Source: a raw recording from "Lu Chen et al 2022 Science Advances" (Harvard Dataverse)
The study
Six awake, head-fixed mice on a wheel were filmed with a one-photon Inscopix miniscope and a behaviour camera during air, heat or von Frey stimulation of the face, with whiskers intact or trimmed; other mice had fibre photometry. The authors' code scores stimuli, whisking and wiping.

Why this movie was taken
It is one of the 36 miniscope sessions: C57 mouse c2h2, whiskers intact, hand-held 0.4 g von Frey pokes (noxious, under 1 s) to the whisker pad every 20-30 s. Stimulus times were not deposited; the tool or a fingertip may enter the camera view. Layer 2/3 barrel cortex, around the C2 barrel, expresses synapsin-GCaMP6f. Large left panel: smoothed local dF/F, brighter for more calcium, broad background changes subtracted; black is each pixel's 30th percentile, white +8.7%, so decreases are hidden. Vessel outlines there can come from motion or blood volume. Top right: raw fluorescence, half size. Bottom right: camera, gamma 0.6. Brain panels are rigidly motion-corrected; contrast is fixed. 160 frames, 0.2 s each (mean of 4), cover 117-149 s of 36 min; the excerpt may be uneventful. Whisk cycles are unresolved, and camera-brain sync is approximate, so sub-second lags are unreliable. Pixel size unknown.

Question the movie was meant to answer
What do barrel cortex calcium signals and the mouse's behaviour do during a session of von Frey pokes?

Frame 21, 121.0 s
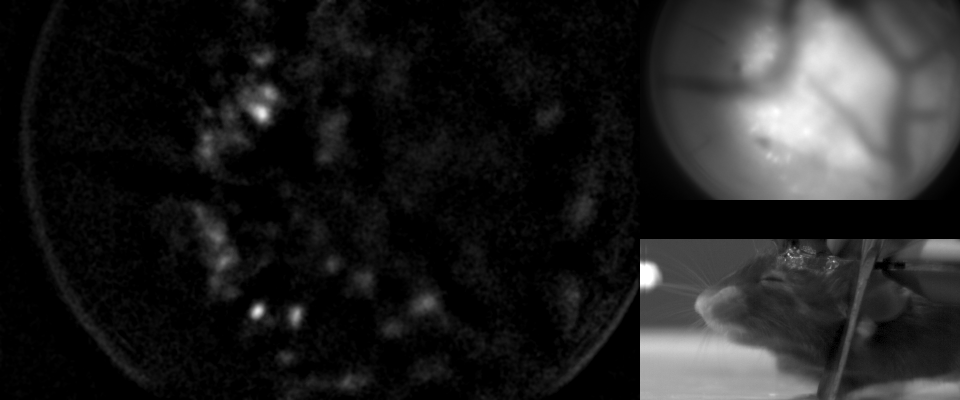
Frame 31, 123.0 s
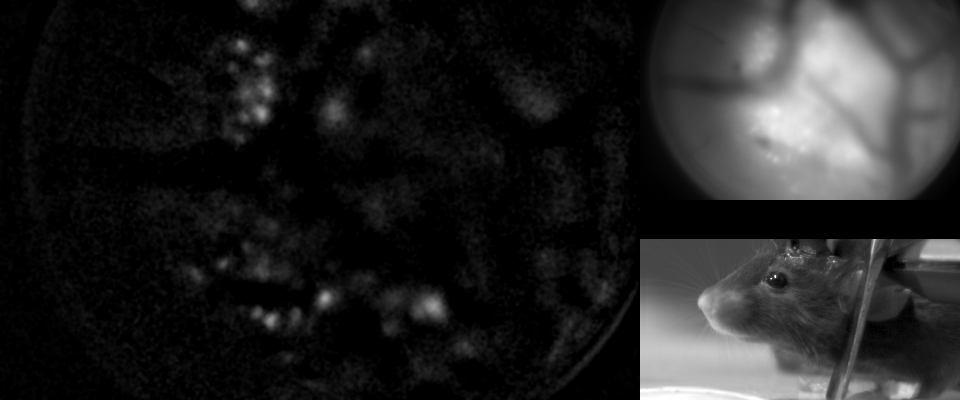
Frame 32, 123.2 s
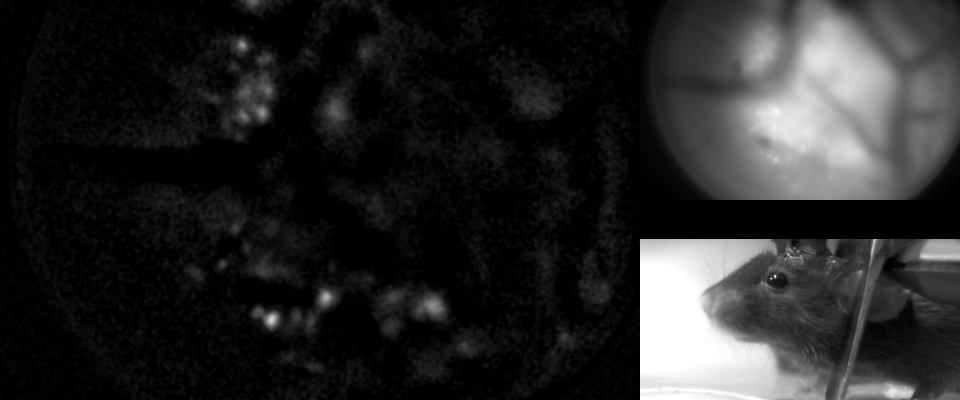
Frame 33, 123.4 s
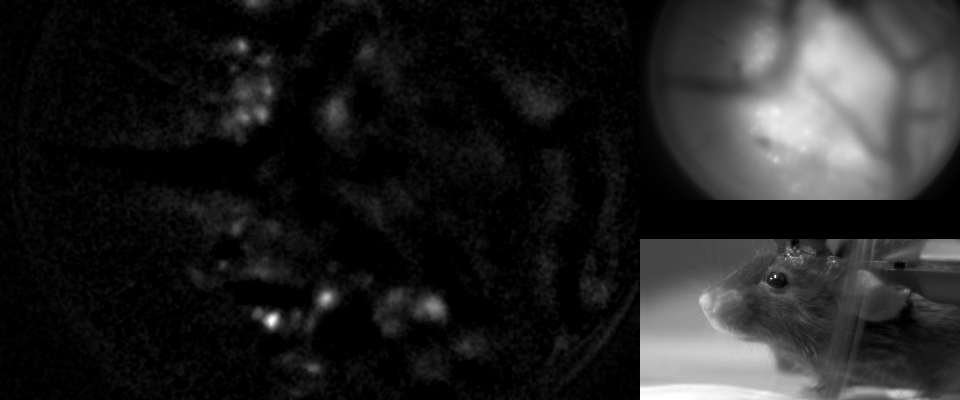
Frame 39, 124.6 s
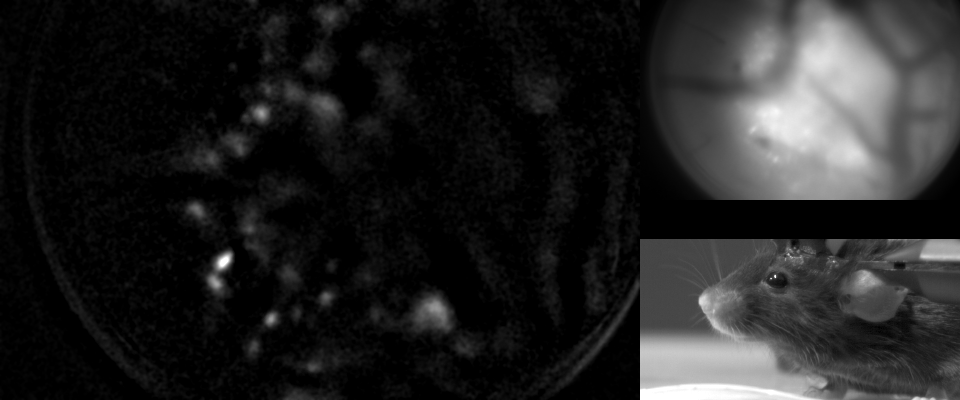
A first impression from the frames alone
The pair of low cells lit at the first poke fires together again about six seconds later, in stillness and more strongly. In the close-ups, the two compact spots at the lower edge at 121.0-121.4 s and the two at 126.9-128.9 s fall at the same positions with the same separation, so they are probably the same two cells. My notes called the later ones 'two more lower cells' and missed the match. No filament touches the mouse at the second event, it stands still, and both spots are brighter than at the poke. The left site is also active at other times, for example at 117.0 and 131.5-132.3 s, so it is not selective for the poke. The inference is that a poke-recruited pair was reactivated offline, or that a strongly connected pair fires together whatever the drive. A shared focus change at the stop could enhance both. One repeat is weak evidence.

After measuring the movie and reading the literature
Two poke-lit brain cells light together again
Two cells in a mouse's whisker cortex that lit up around one face poke lit up together again about five seconds later while its body was still, but this happened after only one of the two pokes filmed, and neither chance nor an unrelated shared input could be excluded.

A filament touches the nose and whisker pad of a head-fixed mouse at about 120 s, and two small cells at the lower edge of the labelled part of barrel cortex light up, the right as contact begins and the left about half a second later. About five seconds on, with the trunk still, two spots light again. The first reader asked whether they are the same cells. They are: centroids agree within about one pixel and both are compact each time. In the unsaturated raw panel the second rise is 2.5 times larger for the left cell and 1.5 for the right. The observation stands, for one pair after one of two pokes.

The cause is untested in the way it needs: full-session traces with every poke scored are not in the excerpt, and the tests that could be run are mostly negative. The pair does not respond to the second poke, and both cells rise 1.4 s apart at frames 86-93 with no poke, so they are not tied to pokes. The second stop brightens vessels but not the pair, so it is not tied to stopping.

The second event is not wholly still: an object sweeps behind the nose at frame 42, and pad and whiskers move at frames 44-46. I first took movement as the driver, but only 2 of 12 pad-motion bouts contain both cells' onsets, and pad motion at onsets is no higher than shifted times (P=0.54). A particular movement or startle remains possible; movement in general is not supported.

Is it more than chance? Shifting one cell's train gives P of 0.04-0.06 before allowing for having picked the pair. A loose population test looked strong (7 of 10) but failed when neighbours and diffuse patches were excluded (P=0.285). The strict pair count after this poke is 3 against 0.42 expected, one trio (P=0.013, uncorrected). Across 11 other pokes in six movies, 255 pairs gave 10 later and 10 earlier co-firings.

Clipping, background subtraction and frame averaging alter sizes and blur lags, but they do not make the pair: the raw panel shows it, and image shift is about 0.1 px. Excerpting matters more: in 32 s a single coincidence can look like a rule.

I therefore leave the cause open: chance, or a shared input not specific to the poke. The nearest paper opened, PMC9534770, finds evoked and ongoing assemblies distinct in awake auditory cortex. What remains new is one example, not a rule. The source paper was not found; only its record was read.

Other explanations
1) MOVEMENT OR AROUSAL DRIVE (about 20%; narrowed from my first view). For: pad motion and whisker repositioning, just after a bright object passes, coincide with the second event. Against: only 2 of 12 pad-motion bouts (threshold 2.0; 2 of 13 at 2.5, 0 of 10 at 3.0) contain both cells' onsets; pad motion at onsets is 2.33 against a shifted mean of 2.65, P=0.54; correlations of pad motion with the rises are -0.05 and -0.04. Paw wipes and illumination jumps contaminate the pad measure, so a specific movement or startle is not excluded. Other object passages (frames 32-33, 133-135) do not light the pair.
2) POKE-SPECIFIC OFFLINE REACTIVATION (about 7%). For: strict pair count 3 against 0.42, P=0.013; pre-poke count 0, though the pre-poke window was only 14 frames; no filament contact is visible at the second event. Against: 1 of 2 pokes; the three pairs are one trio including a diffuse site (204,138); pooled pokes 10 after and 10 before; population overlap P=0.285.
3) FOCUS, MOTION, HAEMODYNAMIC OR PROCESSING ARTEFACT (about 3%). For: a vessel outline brightens at frames 45-60, and background subtraction can shape spots. Against: raw panel agrees, shift about 0.1 px, and the second stop has vessel changes without the pair.
Remainder (about 4%): something not listed.

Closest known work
NEAREST OPENED: PMC9534770 (passages; Filipchuk et al.): compares sound-evoked and ongoing assemblies in mouse auditory cortex. Evoked assemblies are distinct from ongoing ones in wakefulness; its introduction cites earlier similarity, first seen under anaesthesia, and notes that ongoing activity follows arousal and facial movement. Same: whether evoked groups recur. Differs: auditory, many trials, whole assemblies. Left as new: only one example of a pair recurring seconds after a facial poke in barrel cortex, with no established rule.
PMC6565743 (opened, passages): barrel cortex layer 2/3 in running mice; running raises activity, whisking onset at rest recruits about 3% of layer 2/3 cells, and rest cells are rare. Same: area and layer. Differs: no noxious poke, no pair recurrence.
PMC9243138 (opened, passages): barrel field units respond to von Frey on the whisker pad. Differs: electrophysiology, 10 g, no later reactivation in the passages read.
Miller et al. 2014 and Luczak et al. 2009 appear only as references in PMC9534770; not opened, leads only.

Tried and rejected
- Movement drive as the leading explanation: demoted after a check (2 of 12 pad bouts, P=0.54).
- A first population test looked strong: 7 of 10 poke-recruited sites re-fired, 3.1 expected, Fisher P=0.004. Profiles showed that (213,114) and (219,131) had almost no net rise at the poke, (204,138) was diffuse and (226,258) neighboured the later cell at (232,256). With local-contrast onsets, 4 of 7 and P=0.285 after searching windows.
- Same-mouse trimmed session first gave 7 of 8 (uncorrected P=0.008); strict P=0.955.
- Focus or vessel artefact: not supported.
- 'Any stop lights the pair' and 'only a poke lights the pair': both rejected.
- Right-before-left order holds at two episodes and reverses at the third; not interpreted.
- A check crashed on the last two movies; a check reran the pair count on all six, but the population test was not rerun for those two.
- Not runnable: all-session traces and scored pokes.

